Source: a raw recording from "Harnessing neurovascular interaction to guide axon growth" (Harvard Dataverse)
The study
The authors grow microvessels from human brain endothelial cells (hCMEC/D3) and brain vascular pericytes in a collagen/hyaluronan gel inside a microfluidic device, and test their barrier function, among other properties.

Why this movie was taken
It is one of several stage positions recorded in device 5, inferred to be a pilot of the barrier assay. The collection was made to compare dye outside and inside vessels over time; not every field need contain a lumen. 4-kDa FITC-dextran is perfused through the gel, outside the vessels (cells and dye inferred from the paper). No thrombin is listed; culture is about day 6, condition unknown. Grey is 488 nm fluorescence: GFP pericytes (bright cells) and dextran (diffuse) share it; endothelial cells are unlabelled, and dye-excluding cells or lumens look dark. One live confocal plane, 1.24 µm/pixel, 204 frames over 132.8 min, 30 s apart (about 40 s from frame 128), with pauses before frames 13, 67, 128, 174, 181, 189 and 197. Pump: unknown at first, 1 µL/min from frame 67, 3 µL/min from frame 128. Perfusion onset is unrecorded. Contrast is fixed (gamma 0.7). Frames are not registered, so drift can move cells or take them out of plane; seams, stray planes and the abrupt view change at frame 204 are artefacts.

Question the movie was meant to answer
How does dextran signal change over time in the gel and in any dark, dye-excluding regions?

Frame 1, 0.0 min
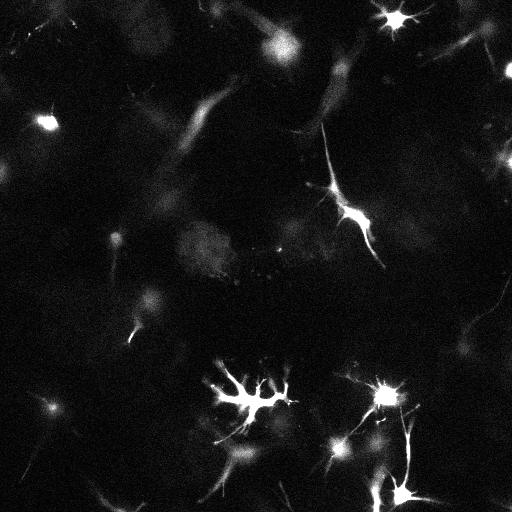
This is an engineered piece of brain microvasculature. Brain endothelial cells in a collagen/hyaluronan gel can assemble into hollow tubes, sealed by tight and adherens junctions. In the brain, pericytes settle on the outer face of such tubes, share their basement membrane, and through contact and secreted signals help tighten junctions and restrain transcytosis. The assay tests that seal from the outside: 4-kDa dextran, small enough to move readily through the gel's pores, should fill the matrix, while an intact endothelium should delay its entry into a lumen.

At this moment the GFP pericytes are almost the only signal. They are well spread in three dimensions: some are stellate with short spikes, one near the lower middle is heavily branched, others are elongated, and two lower cells appear linked by a process. Such shapes suggest cells gripping and probing matrix; none clearly outlines a tube. Blurred cells probably lie above or below the plane.

The gel between them is nearly black, so little or no dextran has reached this plane at a detectable level. Without dye outside, an empty lumen, unlabelled endothelium and bare gel look alike, so the broad dark area above the branched pericyte cannot yet be called a vessel.

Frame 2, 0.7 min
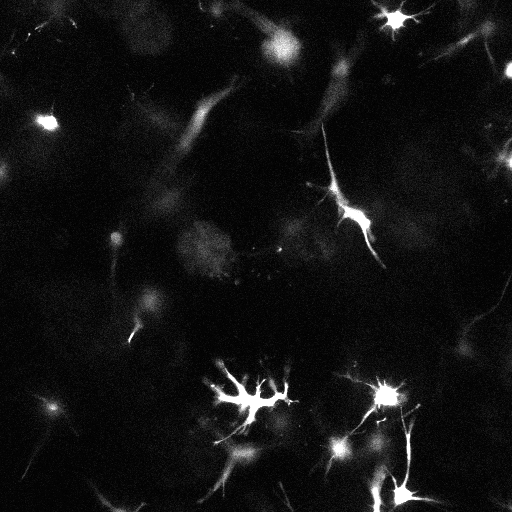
The system is essentially unchanged over these 30 seconds. The pericytes keep their positions and arms: the heavily branched cell holds every major branch, and the lower cell pair stays joined by its process. Pericyte bodies and thick processes generally remodel over many minutes to hours, because cells must build actin and turn over matrix adhesions to move, so this stillness is expected and says little about their health. A few fine tips and a faint thread beside the dim rounded cell look slightly different, but a tiny focus shift would do the same, so I would not call it protrusion.

The gel shows no rise in dextran and no advancing front; it is marginally blacker than in the first frame by the same small amount everywhere, which is an image offset rather than dye leaving. Either dye has not yet arrived or its concentration here is still below detection. With no outside-to-inside gradient to see, barrier function remains untested, and the dark area above the branched pericyte is still unidentified. These frames serve as a near-dye-free baseline.

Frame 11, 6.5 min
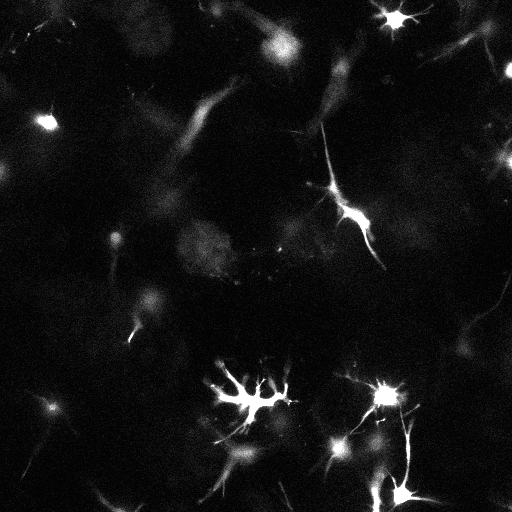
The pericytes are holding their shapes, and the gel is still waiting for detectable dye. Over about four and a half minutes the branched cell keeps its main arms, the spindle-shaped cell keeps its long tail, and the lower pair stays linked. Fine exploratory protrusions can turn over within minutes, so this persistence favours arms anchored to the matrix over active probing, which slightly weakens my earlier "probing" reading. The faint specks beside the dim rounded cell vary in visibility without a consistent direction. They could be vesicles, cell fragments or thin processes crossing the focal plane, and I cannot tell which.

The matrix shows no brightening at all and no front: its level stays flat throughout. Dextran of 4 kDa diffuses at about 135 µm²/s in solution and only slightly slower in plain collagen gel [PMC3842966], so it should spread roughly 250 µm in this time, and a substantial source at the field's edge would probably have begun to show. Dye is more likely still upstream, or too dilute to detect. The dark area above the branched cell remains unidentified, and the barrier untested.

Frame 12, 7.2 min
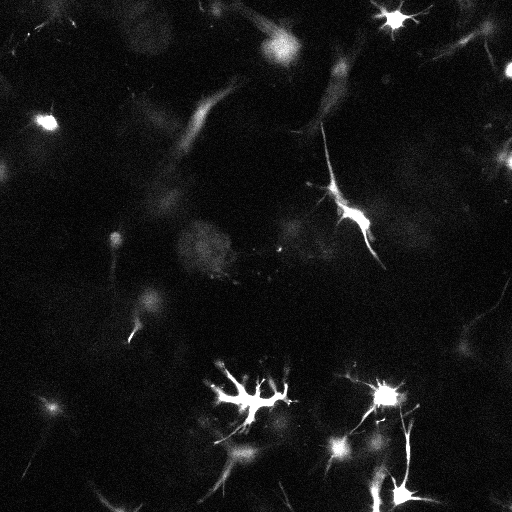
The pericytes show no remodelling over these 30 seconds. The branched cell keeps every main arm, the spiky cell stays joined to its neighbour by the same process, and the spindle-shaped cell still ends at the same tip. The faint upper extensions of the branched cell and the specks near the dim rounded cell differ slightly, but thick, in-focus arms do not. A small focus change explains that better than protrusion or retraction.

The gel looks slightly less black, but this is not dextran arriving. The lift is equally large on every side of the field, appears in one step, and only returns the gel to its level in the very first frame. Dye diffusing in from a channel would brighten the near side first and build over minutes, whereas this is a whole-image offset. Five and a half minutes into the recording the matrix is therefore still at its dye-free baseline. No dye-excluding lumen can be revealed yet, and the barrier remains untested.

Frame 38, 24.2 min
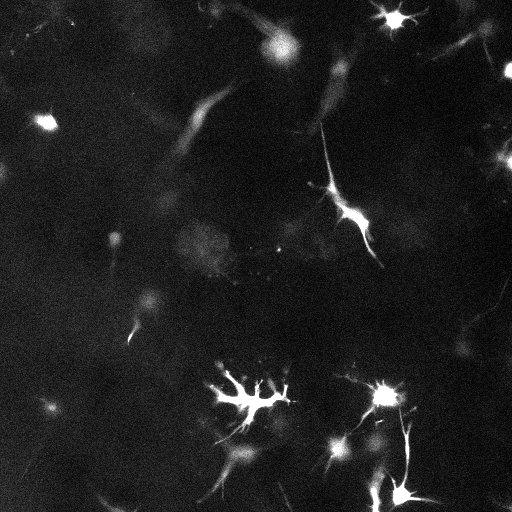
Dextran has now reached this part of the gel. On the recording schedule, the matrix around the small stellate and tailed cells starts to brighten at about 8 to 10 minutes, after the first pause, and the gel beyond the spindle-shaped cell follows some 4 minutes later. The rise is steady and one-sided: by about 21 minutes the tailed-cell side carries roughly two and a half times the dye signal of the far side, half a millimetre away. The gradient is smooth with no sharp front, as expected when small dextran diffuses through open pores, perhaps helped by slow interstitial flow.

The broad central darkness above the branched pericyte lies farther down this gradient, so late arrival explains much of it. Within it, though, faint patches above the branched cell and between it and the spiky cell already carry roughly 40% less dye signal than the gel on all sides of them. That local deficit is the first hint of dye-excluding structures, but I see no wall.

The pericytes keep their main arms. The fading of the small stellate cell's thin tail is probably lost contrast or a focus shift, not retraction.

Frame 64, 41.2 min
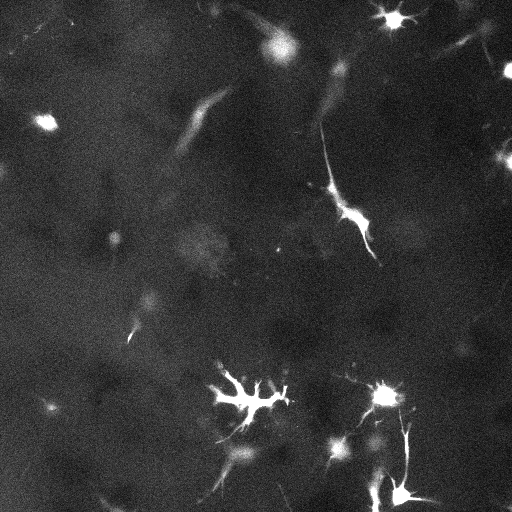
Dextran keeps moving into the gel, and dye-poor spaces now stand out against it. Over about 13 minutes the dye signal in the matrix triples, and the gel beyond the spindle-shaped cell joins in, though it still lags the tailed-cell side. Spread over hundreds of micrometres on this timescale fits diffusion of 4-kDa dye, though slow flow could contribute.

Much of the central dark area above the branched pericyte has partly filled, so late arrival explained much of its darkness. Two soft patches remain there, with another between the branched and spiky pericytes, and a dark halo and streak are plain around the round tailed cell by about 27 minutes on the recording schedule. Brighter gel surrounds each of them, so the gradient alone no longer explains them. Their signal does rise, but in step with the gel, staying near two thirds of it. That fixed fraction suggests structures that exclude dye and are overlaid by out-of-plane haze, rather than spaces filling with a delay. Unlabelled endothelial cells, a tight lumen or dense matrix could do this; the blurred edges cannot decide.

The pericytes keep their main arms. Several faint processes dim, probably from lost contrast or focus rather than retraction.

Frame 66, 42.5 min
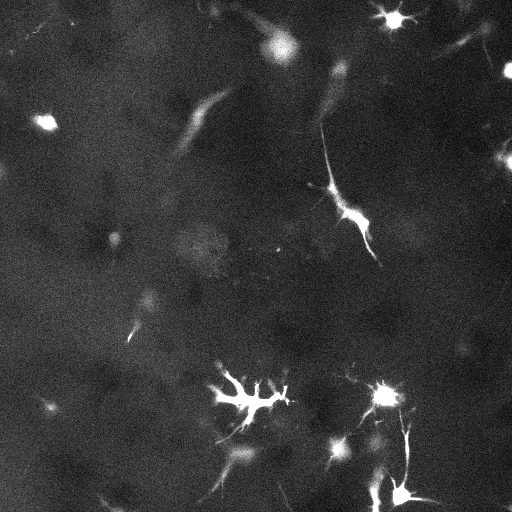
The pericytes are stationary over this minute, but the gel is still taking up dextran. The matrix brightens by a few per cent, frame after frame, at the same pace as in the preceding minutes, so influx has not reached a plateau. The gradient persists, brighter around the tailed cells and dimmer beyond the spindle-shaped pericyte.

The dark halo and streak at the round tailed cell persist, as does a soft dark patch between the branched and spiky pericytes. Their persistence argues against noise, but none shows a continuous wall or catches up with its surroundings, so they could be unlabelled endothelium, tight lumens, dense matrix or simply dye-poor gel.

The pericytes hold their main arms. The spindle cell's fine side branches sharpen while faint processes on other cells fade; a slight focus shift explains these opposite changes better than simultaneous protrusion and retraction. By frame count, the 1 µL/min setting is about to begin, making this pre-pause pace of loading a useful reference for what follows.

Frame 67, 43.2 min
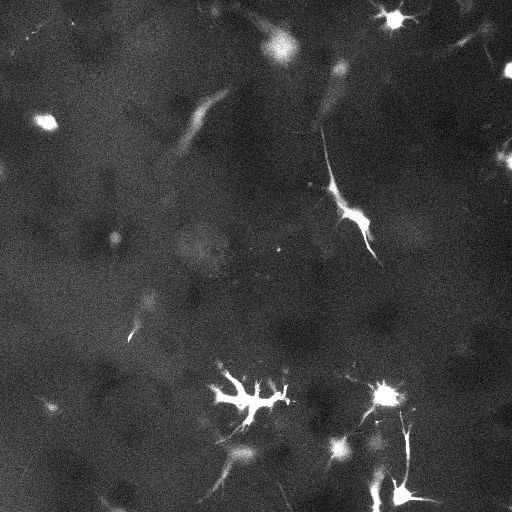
Dextran has continued to load the matrix, and the gel lagging beyond the spindle-shaped pericyte joins in: it brightens out to the spiky cell, narrowing the earlier gradient slightly. This step spans a pause of about five minutes and the start of nominal 1 µL/min pumping. The dye signal has grown by about a fifth, which is what the pace before the pause would have delivered in that time, so ongoing influx is enough to explain it and no effect of the pump is visible.

As their surroundings brighten, soft dark patches stand out more: two above and beside the branched pericyte, one between it and the spiky cell, and others near the lower cells. Brighter gel lies between them, so late arrival down a simple gradient explains them less well. They probably exclude dye, as endothelial cells or lumens would, but their blurred edges show no wall and could be out-of-plane structures.

The pericytes keep their main arms; dimming of the spindle cell's upper tail fits focus better than retraction.

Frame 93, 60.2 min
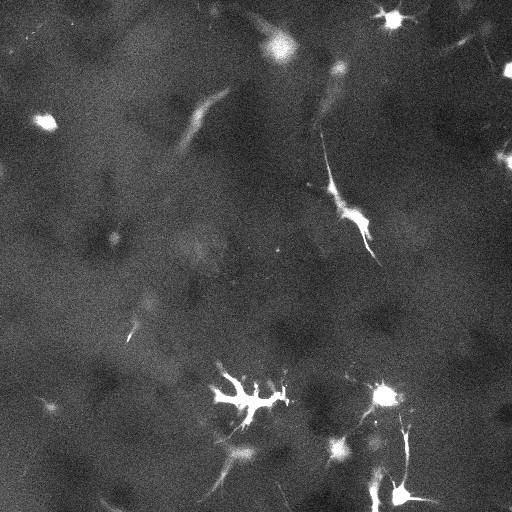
The gel keeps taking up dextran under the nominal 1 µL/min flow. The matrix signal climbs by about 30% through these 13 minutes, a little slower than before the pump step, and the lagging gel beyond the spindle-shaped and spiky pericytes gains proportionally more, so the side-to-side gradient flattens further, with no front or surge. That fits small dextran diffusing through open gel; any contribution from flow cannot be separated.

The more telling result is what does not equalise. The two patches above the branched pericyte, the one between it and the spiky cell, and the halo and streak at the round tailed cell hold their places. They look clearer because the gel is brighter; relative to it they stay at about two thirds to three quarters. In open gel, 4-kDa dye should even out over tens of micrometres within a minute or so, so late arrival is now a poor explanation. These spaces probably exclude or restrict dye, as endothelial cells or sealed lumens would, though dense matrix remains possible. Without resolved walls or clear filling, they cannot yet report permeability.

The pericytes keep their main arms, consistent with stable anchorage.

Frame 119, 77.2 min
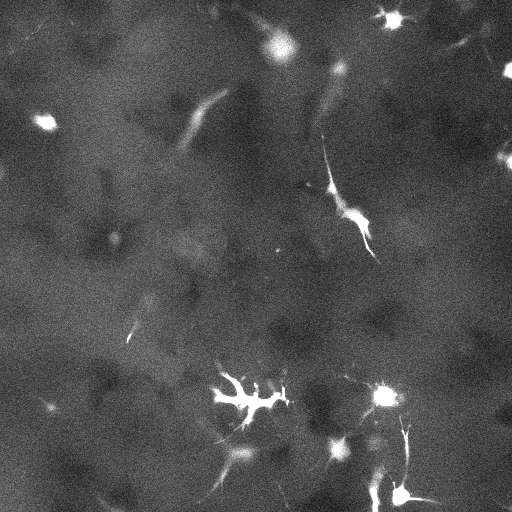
The matrix is still loading with dextran. Its signal climbs by about another fifth over these 13 minutes, with the larger gains beyond the spindle-shaped and spiky pericytes and no front, as expected while a source keeps feeding the gel and the remaining gradient relaxes by diffusion, perhaps aided by flow.

The dye-poor patches above the branched pericyte, and the one between it and the spiky cell, keep their places and outlines, and stay near two thirds of the surrounding signal. None catches up, so the restriction has outlasted any delay open matrix should impose. If these are closed lumens, tens of micrometres wide, an endothelium with a permeability well above about 10⁻⁶ cm/s should by now have let them fill visibly. Optimised hCMEC/D3 monolayers pass 4-kDa dextran at about 10⁻⁵ cm/s [PMC3623852], which would fill such a space within minutes. That tilts me toward solid clusters of endothelial cells over lumens with ordinary hCMEC/D3 walls, although out-of-focus dextran haze prevents a permeability measurement.

The pericytes keep their bodies and main arms. Fine tips dim together on the branched, spiky and spindle cells, which fits a slight focus drift better than coordinated retraction.

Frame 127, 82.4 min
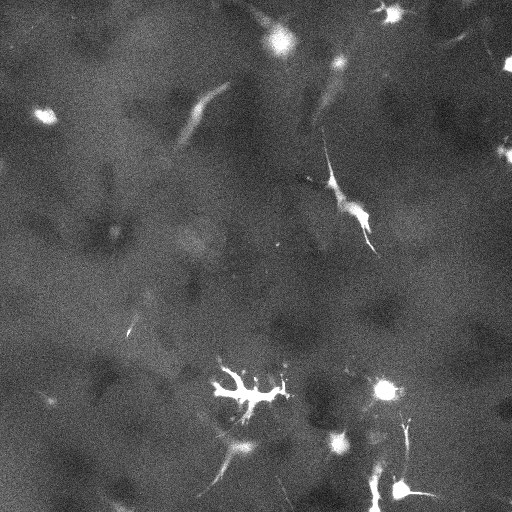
The gel is still loading, though these four minutes are too short to show much: its dextran signal rises by about 4%, the same pace as before, with no front. The tailed-cell side keeps a lead of about a quarter over the gel beyond the spindle-shaped cell, so loading is neither even nor finished. By frame count this is the last view before the nominal 3 µL/min step, so it is the reference for judging faster flow.

The patches above the branched pericyte, and the one between it and the spiky cell, stay dye-poor. The latter looks crisper as the focal plane changes, and a narrow dark streak beside the spindle cell's side branch is clearer. That favours discrete excluding structures, perhaps unlabelled endothelial cells or lumens, though no wall is resolved.

The pericytes are not migrating. Late in this interval all of them jump together by about 7 µm within a single 30-second step, while the spiky cell's link to its neighbour fades and other cells sharpen. A small stage or gel displacement with refocus explains this better than process retraction.

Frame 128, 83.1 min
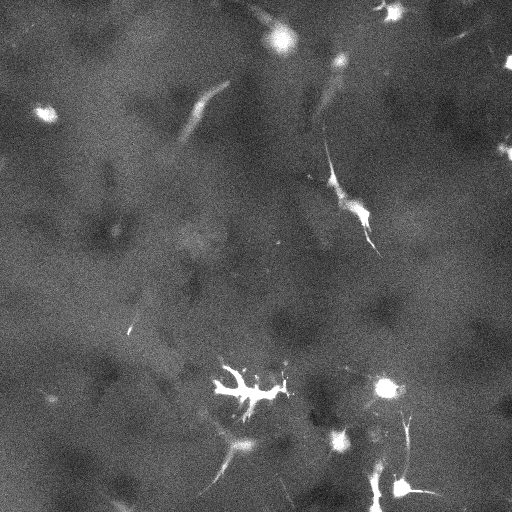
The tissue takes the nominal step to 3 µL/min without an obvious response. This interval spans a pause of almost nine minutes. The matrix is about 10% brighter with dextran, most around the spindle-shaped and spiky pericytes, and that is just what the earlier pace would have added over the pause, with no front or surge. Faster flow has therefore produced no detectable change here so far, which does not show whether it reaches this plane.

The patches above the branched pericyte, and the one between it and the spiky cell, remain dye-poor, at an unchanged fraction of the surrounding gel. No sudden filling suggests that faster flow has breached a barrier, though solid endothelial cells would look the same.

The pericytes shift together by a few micrometres, so this is displacement of the gel or stage, not migration. The branched cell's upper tip fades while a thread reaching the spiky cell, and an arm of the cell below the branched one, become clearer. These opposite changes fit refocusing better than remodelling.

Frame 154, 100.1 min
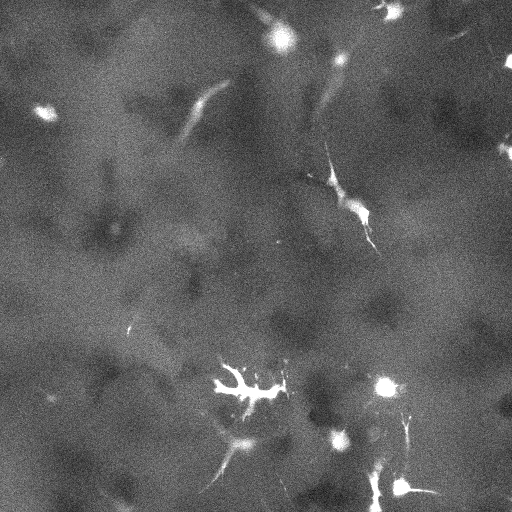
The matrix goes on loading with dextran at nominal 3 µL/min, without reaching a plateau. Over about 18 minutes its signal climbs by roughly 17%, more around and beyond the spiky pericyte, which is the same steady pace as before the flow step. There is no front or surge.

The excluding spaces still do not catch up. The two patches above the branched pericyte, and the two-lobed one between it and the spiky cell, keep their positions and outlines, and stay near two thirds of the gel. A closed lumen tens of micrometres wide, with a wall permeability near 10⁻⁶ cm/s, should largely equilibrate within an hour, so this persistence favours either solid endothelial clusters or lumens with a wall at least tenfold tighter than hCMEC/D3 monolayers usually make. Their compact shapes show no tube, although a tube cut crosswise could look similar.

The narrow dark streak at the spindle cell's side branch is clearer, possibly an unlabelled cell touching this pericyte. Fine tips fade on several pericytes while their bodies and thick arms hold, so refocusing explains this better than retraction.

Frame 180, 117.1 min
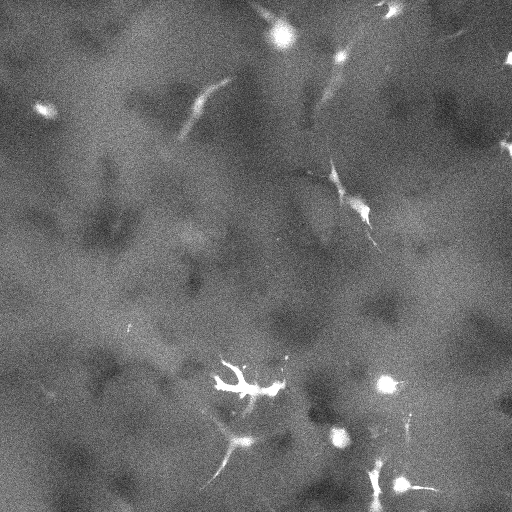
The gel is still loading steadily, and the dye-poor spaces still resist filling. Over these 19 minutes the matrix signal climbs by about another fifth across the field, again without a front or surge. A two-minute acquisition pause falls near 110 minutes on the recording schedule, yet no space abruptly fills or empties across it.

The two patches above the branched pericyte stay at about two thirds of the surrounding gel, as does the two-lobed one beside it. Its lower lobe, still the darkest and sharpest, curves against a rounded pericyte. That could be pericyte-endothelium contact, but the cell may simply lie nearby. Because the patches are not black and brighten in proportion to the gel, out-of-plane dextran haze probably supplies much of their signal, so weak leakage into a lumen could be hidden. Solid endothelial clusters and tight lumens remain indistinguishable.

The round tailed pericyte fades almost completely into its dark halo, which stays, so this cell probably lies just above or below the excluding body. Other pericytes keep their bodies and main arms. They shift together by about 3 µm near 101 minutes; the forked process and the branched cell's lower arm fade while the spiky cell's side spike sharpens, which fits refocusing better than remodelling.

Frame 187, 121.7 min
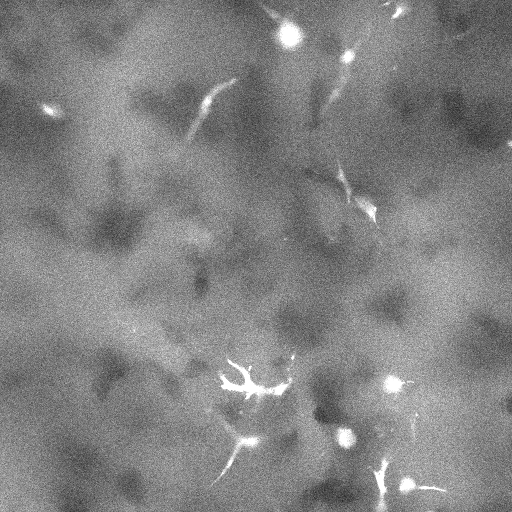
Dextran loading suddenly accelerates. After almost two hours of slow climb, the matrix brightens by more than a third in five minutes, about nine times the earlier pace. The rise starts near 117 minutes on the recording schedule and is seen on every side of the field. It is smooth and continues after a brief sideways jump of about 6 µm, so a step change of plane does not explain it, and the pericytes' own GFP does not brighten in step, which argues against stronger illumination. A new pulse of dye reaching this gel is the best reading, perhaps flow at the nominal 3 µL/min finally delivering more, but nothing here shows what set it off; slow focus drift may add to it.

The dye-poor spaces do not fill. The patches above the branched pericyte, and the two-lobed one beside the rounded cell, brighten at once but stay at about two thirds of the gel. Such an instant, proportional rise is what out-of-plane haze would give; a leaky lumen should have lagged behind. That supports exclusion, but gives no evidence for a lumen over solid, unlabelled endothelial cells.

The branched cell's lower arm and the thin tail below the spindle cell fade while thick arms hold, fitting refocusing better than retraction.

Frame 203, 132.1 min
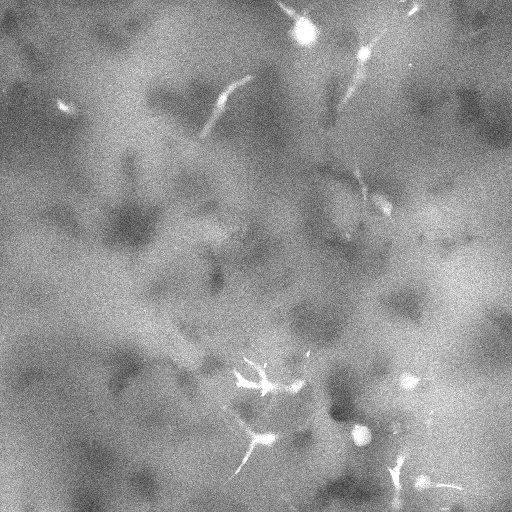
The surge of dextran runs its course, and the gel levels off for the first time. Signal keeps climbing quickly to about 125 minutes, most strongly beyond the spiky pericyte, then is nearly flat to 132 minutes. This once-lagging side is now among the brightest. Diffusion from the original source side should level the gradient, not overshoot it, so flow may now bring dye by another route. Alternatively, the changing focal plane, or uneven illumination or depth, could explain it. Acquisition pauses fall near 122 and 128 min, with no abrupt jump.

The patches above the branched pericyte and the two-lobed one beside the rounded cell still exclude dye, at about two thirds to three quarters of the gel even after it has levelled off. The dark streak at the spindle cell sharpens into a curved band crossing its process and partly bordering brighter gel. That is probably an elongated, unlabelled endothelial cell or strand contacting or passing the pericyte. The incomplete border does not establish a tube, so barrier tightness remains unresolved.

The pericytes drift together by about 20 µm, not by migration. The spindle and spiky cells dim while the tail of the cell below the branched one stays sharp, favouring refocusing over retraction.

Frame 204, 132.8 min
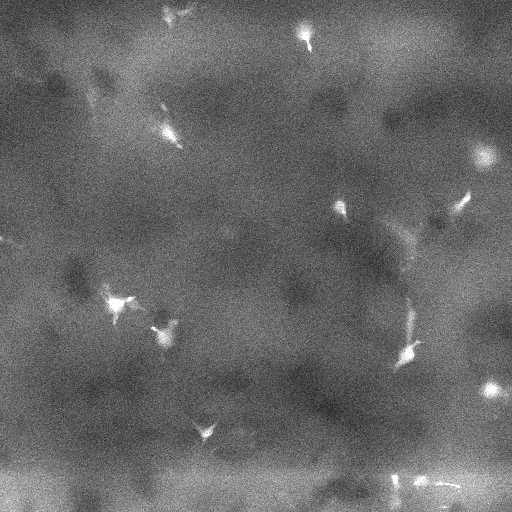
The tissue has not rearranged: almost all of this last frame samples a different plane or position. The familiar branched, spindle-shaped and spiky pericytes are replaced at once by other pericytes, stellate or rounded with short spikes, and no cell crawls or reshapes this far in 40 seconds. A strip along the lower edge still belongs to the old view, where the round pericyte with its thin process, the base of its forked neighbour and the dark patch beside them are unchanged.

The lower dextran signal elsewhere is therefore not washout, and the missing dye-poor patches have not filled. The newly sampled gel also carries diffuse signal, probably dextran, and soft dark patches, but without a time course they could be excluding cells, lumens or uneven loading.

The usable record ends at 132.1 min: dextran loaded the matrix over tens of minutes while several spaces stayed dye-poor. That shows persistent exclusion, but whether tight lumens or solid endothelial cells cause it remains open.

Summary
In this engineered microvasculature, brain endothelial cells can form sealed tubes that pericytes support from outside. Dextran outside tests that seal: 4-kDa dye should cross the gel's pores easily and enter a lumen only as fast as its wall allows. Times here follow the recording schedule, which includes the pauses. The gel was dye-free to 5.5 min. Dextran then rose from the tailed-cell side from about 8 to 10 min, and from about 13 min on the far side, without a front. Loading continued for almost two hours at a slowly falling, then steady pace: at 70 min the gel held only about 40% of its final signal, and at 116 min about 60%. The nominal steps to 1 µL/min (40 min) and 3 µL/min (79 min) changed nothing visible. Between about 117 and 125 min the gel brightened roughly ninefold faster at first, gaining over half again, then levelled off to 132 min. Dye-poor spaces were detectable by about 21 min and kept their places. Pericytes held their bodies and thick arms without migrating, though the view jumped and drifted and many fine processes were lost from it. Frame 204 (132.8 min) mostly shows another plane or position.

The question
The movie answers this partly. Gel dextran rises throughout: zero at first, one-sided at 21 min, broad by 53 min, still climbing at 97 and 116 min, surging near 120 min and flat only in the last five minutes. The dark spaces rise too, but in almost fixed proportion. The patches near the branched pericyte stay at about 60 to 73% of the surrounding signal from 25 to 132 min, even through the surge. Slow entry should start near zero, lag and catch up; an instant, fixed fraction fits excluding structures seen through out-of-plane haze. Open gel should have equilibrated within minutes, and hCMEC/D3 monolayers pass 4-kDa dextran at about 10⁻⁵ cm/s [PMC3623852], fast enough to fill a closed space this size within minutes. Solid endothelial clusters are therefore favoured, with unusually tight lumens or dense matrix still possible. No continuous wall or lumen is resolved, so permeability, and any effect of flow on it, cannot be determined. The final frame cannot be compared.

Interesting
1. The late surge appears in three other fields of this device as well, but there it sets in about 4 to 6 min later. A laser or detector change would strike all fields at once, so a travelling pulse of dye is more likely, long after the last pump step. Confidence: moderate that it is dye, low for the cause. Test: log pump pressure and image inlet, gel edges and tracer beads together.

2. Some pericytes sit beside or over dye-poor spaces: the round tailed cell that fades into its halo, the lobe against a rounded cell, and the band crossing the spindle cell's process. These may be early pericyte-endothelial contacts. Confidence: moderate for proximity, low for contact. Test: stain CD31, ZO-1 and collagen IV in the same field, in 3D.

3. Pericytes in this and two other fields followed from the start lose fine processes over the session. Here other pericytes brighten or sharpen meanwhile, and one vanishes whole while its halo stays, so slow focus drift explains most of it; real retraction from light or flow stress is possible. Confidence in retraction: low. Test: registered z-stacks with a membrane marker, varying light and flow separately.

